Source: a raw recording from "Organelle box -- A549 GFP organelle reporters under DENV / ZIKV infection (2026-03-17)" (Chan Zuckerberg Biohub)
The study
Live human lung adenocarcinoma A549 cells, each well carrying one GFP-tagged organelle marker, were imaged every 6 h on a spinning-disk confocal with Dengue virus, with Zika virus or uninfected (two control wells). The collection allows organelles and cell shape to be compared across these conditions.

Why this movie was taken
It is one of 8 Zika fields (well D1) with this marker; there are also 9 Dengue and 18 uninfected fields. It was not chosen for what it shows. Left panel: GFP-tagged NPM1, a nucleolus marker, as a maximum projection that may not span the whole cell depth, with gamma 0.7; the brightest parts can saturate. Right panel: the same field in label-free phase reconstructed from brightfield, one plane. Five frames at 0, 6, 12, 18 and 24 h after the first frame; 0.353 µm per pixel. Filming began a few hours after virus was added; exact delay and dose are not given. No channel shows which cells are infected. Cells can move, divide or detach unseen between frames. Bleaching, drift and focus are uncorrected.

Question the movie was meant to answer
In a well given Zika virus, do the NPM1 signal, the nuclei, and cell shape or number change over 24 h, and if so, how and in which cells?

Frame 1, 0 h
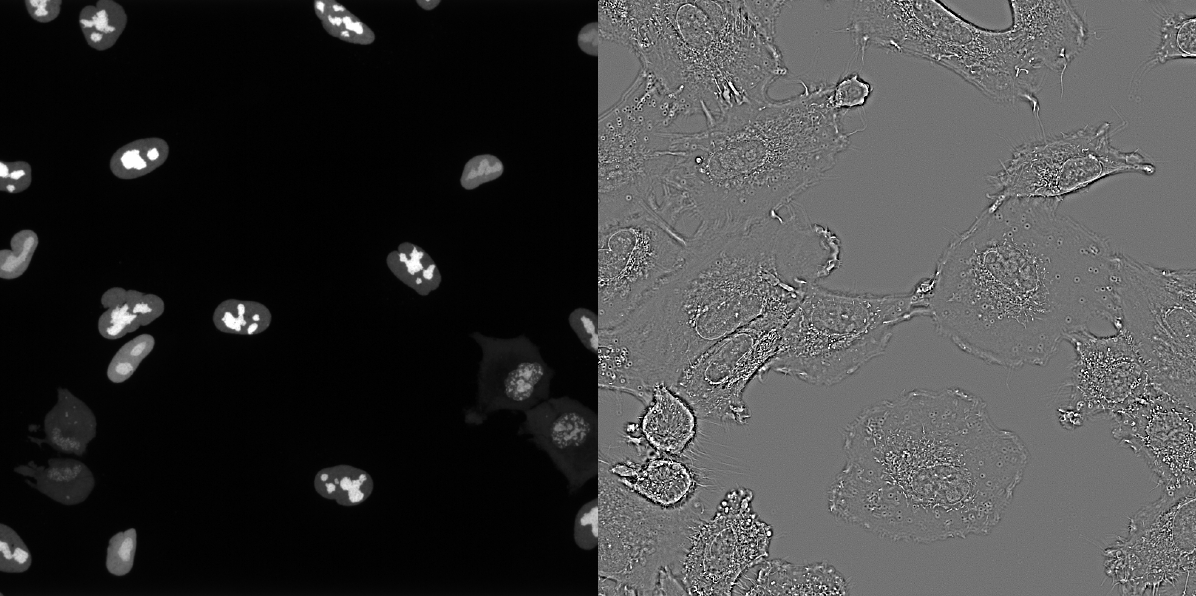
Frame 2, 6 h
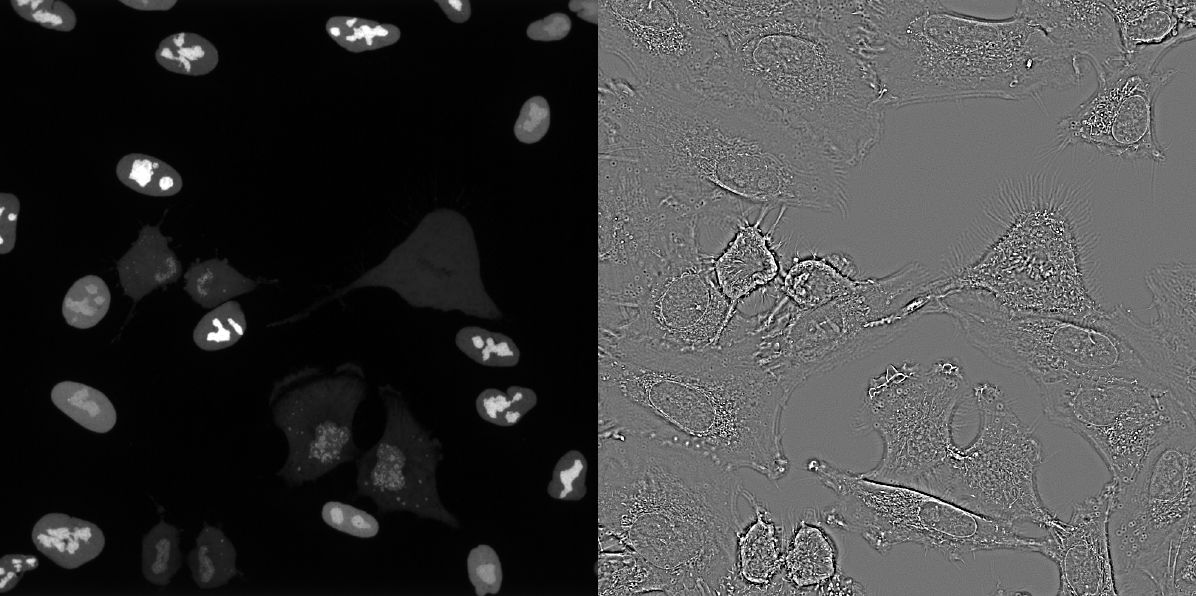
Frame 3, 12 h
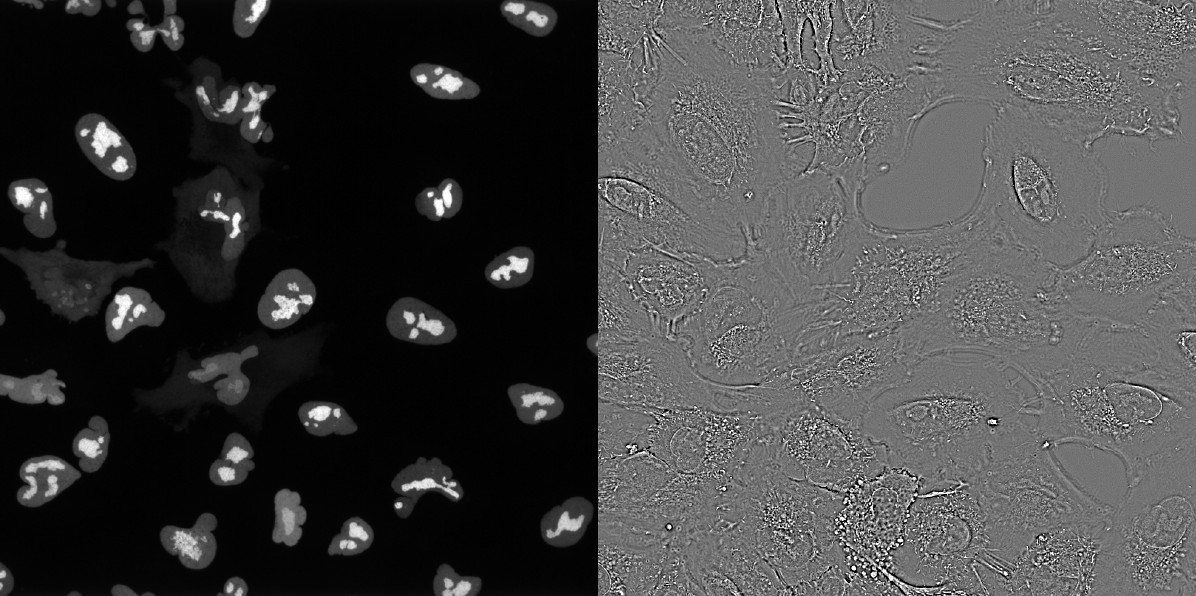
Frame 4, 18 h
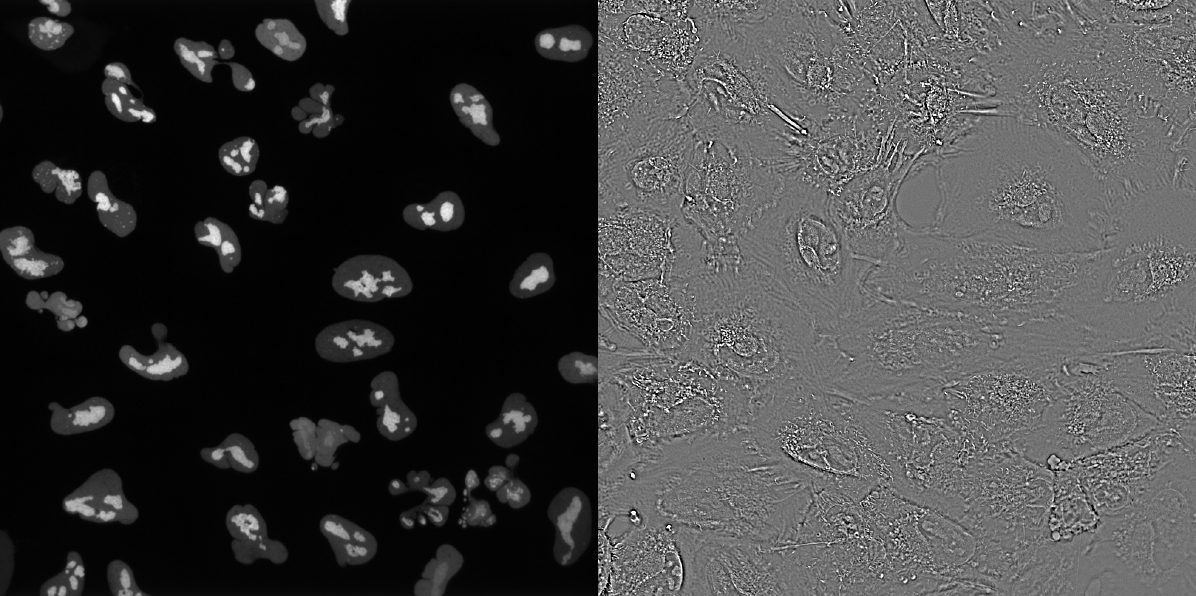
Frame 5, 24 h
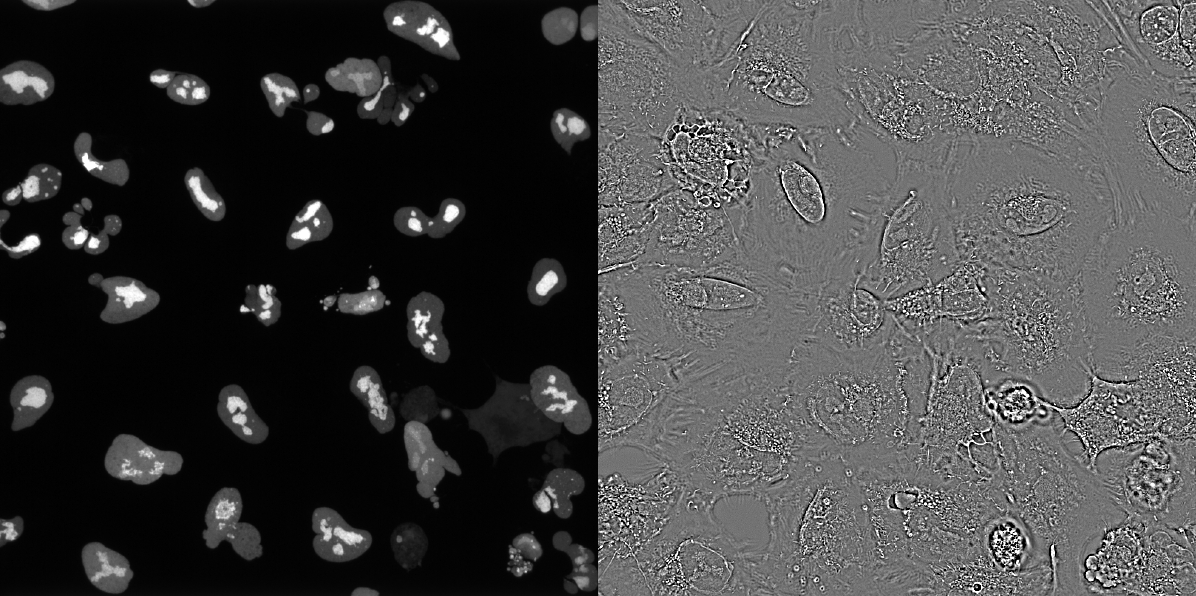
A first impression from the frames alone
NPM1 remains in the cytoplasm although nucleoli are already large. Seen: probable new daughters at 0 and 6 h combine cytoplasmic NPM1 with small nuclear foci only, whereas some cells at 12 h combine cytoplasmic NPM1 with sizeable nucleoli inside misshapen nuclei. Inference: the usual order of mitotic exit may be uncoupled, with nucleoli rebuilding before import is complete, or a lobed envelope may be leaking NPM1. A late but normal stage of mitotic exit could look similar. By 18 h such cells are nearly absent, so the state appears temporary, although the cells cannot be traced.

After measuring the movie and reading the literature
Misshapen-nucleus cells may be finishing division late
At 12 h in a Zika-virus well, two of four cells with a nucleolar protein still in the cytoplasm already have large nucleoli in misshapen nuclei; a milder form occurs in uninfected cells with round nuclei, so late exit from division is likelier than a new defect, but no uninfected cell matched the full combination.

First, the limits. Whether these cells recently divided, ruptured or are infected was not tested and cannot be: frames are 6 h apart, cells are untraceable, and there is no chromatin, NLS or infection marker. No uninfected cell showed the full combination.

NPM1 leaves the nucleolus in mitosis, spreads through the cell, then returns to small foci and later large nucleoli (established knowledge). The first reader proposed that at 12 h this order was broken.

Seen: four cells at 12 h have real cytoplasmic NPM1 with sharp outlines. Two of four, A and B, also have large nucleoli in misshapen nuclei; C has weak nucleoli and D only small foci. B is strongest (N/C 3.2, nucleolar fraction 0.24). By 18 h one complete, faint example remains.

Uninfected cells weaken the idea that coexistence itself is abnormal. Of 11 with usable masks, three with the most cytoplasmic NPM1 have almost no consolidated nucleoli, while eight have nucleoli over 23-31% of the nucleus, five of these with measurable cytoplasmic NPM1. Nucleoli can therefore enlarge before the cytoplasm is cleared. This is read from snapshots. Against my reading, 0 of those five has a lobed nucleus, and B's ring signal (0.021-0.028) is about double the best control (0.010-0.015). The reader's refuting condition, equal cytoplasmic NPM1 in controls, is thus not met, only approached; only 2 of 18 uninfected fields were opened.

Leakage from lobed nuclei is the main rival. For it: 3 of 5 lobed nuclei at 12 h have cytoplasmic NPM1 (one a merged mask), and B's left part is dimmer than its right. Against it: at 18-24 h, 38 of 39 lobed nuclei in two Zika fields fall below the same cut-off, the exception being a fragment. Lobing alone therefore does not usually leave visible NPM1 in the cytoplasm, though faint leaks or resealed ruptures would be missed. One lobed dengue-well cell at 24 h repeats the combination (0.013, N/C 10).

Could the data form have made it? Partly. Maximum projection can lay one cell's nucleus over another's cytoplasm, and A touches a second nucleus; it can also make one folded nucleus look like two bodies. Neither A nor B shows another nucleus to own the cytoplasm, but phase is one plane. Saturation and gamma do not create the cytoplasmic signal. The 6 h sampling can turn a brief normal stage into an apparent state.

The nearest opened paper, PMC5180086, reports Zika-linked mitotic errors in neural progenitors. It makes faulty division plausible; that cause is not shown here. What is left as new is the combination in two cells here and one dengue-well cell. The record reports nothing on it. Verdict: real in 2 of 4 cells, most likely late mitotic exit, uncoupling not demonstrated.

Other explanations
1. Interphase envelope rupture or leak from a deformed nucleus (about 20%). For: at 12 h, 3 of 5 lobed nuclei (solidity <0.88) in the main movie have cytoplasmic NPM1 (A, B, C; A is a merged mask); B's left body is dimmer than its right (median 0.093 v 0.122) though both hold bright nucleoli; one ZIKV_4 12 h cell shows a string of nucleoli with no nucleoplasm visible above cytoplasm (map only; could be early mitosis). Against: at 18-24 h, 38 of 39 lobed nuclei in ZIKV_6 and ZIKV_8 (21 and 18) were below the same cytoplasm cut-off, and the one above is a 168-px fragment. The measure did flag A, B and C. Faint leaks (such as z3 in ZIKV_8, 0.003) and ruptures that resealed between frames would be missed.
2. Virus-impaired import, e.g. nucleoporin cleavage (about 8%). For: PMC7354628, abstract only. Against: the same 38 of 39. No infection marker: untested.
3. Overlapping cells, early mitosis, dying cells or cell-to-cell variation (about 12%). A touches another nucleus; phase does not settle boundaries.
Background glow or gamma is not the cause: outlines are sharp.

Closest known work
Nearest opened: PMC5180086 (passages). Zika-infected human neural progenitors show multipolar spindles, lagging chromosomes, micronuclei and polyploidy in live imaging. Same: the abnormal divisions I infer. Differs: neural progenitors, histone marker; no NPM1 in the passages read. Left as new: only the coexistence of large NPM1 nucleoli with cytoplasmic NPM1 in misshapen A549 nuclei, in 2 cells here and 1 dengue-well cell.
PMC13672370 (opened, one passage returned; abstract): mitotic slippage gives highly deformed nuclei; no virus; no NPM1 passage returned.
PMC13288479 (opened, no match for nuclear shape, nucleolus or mitosis terms; abstract): Zika vesicles cluster on one side of the nucleus in A549.
PMC7354628 (abstract only): dengue/Zika protease targets nucleoporins.
PMC4032110 (abstract only): nucleophosmin at the mitotic chromosome periphery; no virus.
PMC8699624 (abstract only): Zika toroidal viroplasm and microtubules.
The normal return of NPM1 after mitosis is recalled as established knowledge; searches 25 and 30 did not return a paper tracing it.

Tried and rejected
- Control v4 (cytoplasm 0.017, N/C 5.4) looked like a close match, but its sampling point lies at the nuclear edge and the repeat point fell inside the nucleus. It counts among the 5 only because its cytoplasm is plainly visible in the map; its ratio is not used.
- u2 gave three answers: 0.0002 (point off the cell), 0.0235, ring 0.010-0.015. v3 gave 0.0095 and 0.0049. Ratios depend on where cytoplasm is sampled.
- Failed seeds or masks not used: D, t6, v6, d3; Z4 f3 b numbers, Z4 f2, Z4 f4 b, U1 v4.
- 'B's left body has no nucleoplasmic enrichment' (points 0.037-0.052) was not upheld: body median 0.093, though from pixels preselected above 0.055, so biased high.
- Virus-specific lobing: solidity <0.9 from 12 h on is 36%, 36% (Zika), 20% (Dengue), 16%, 31% (uninfected). One control nearly reaches Zika; fields are not replicates; no claim.

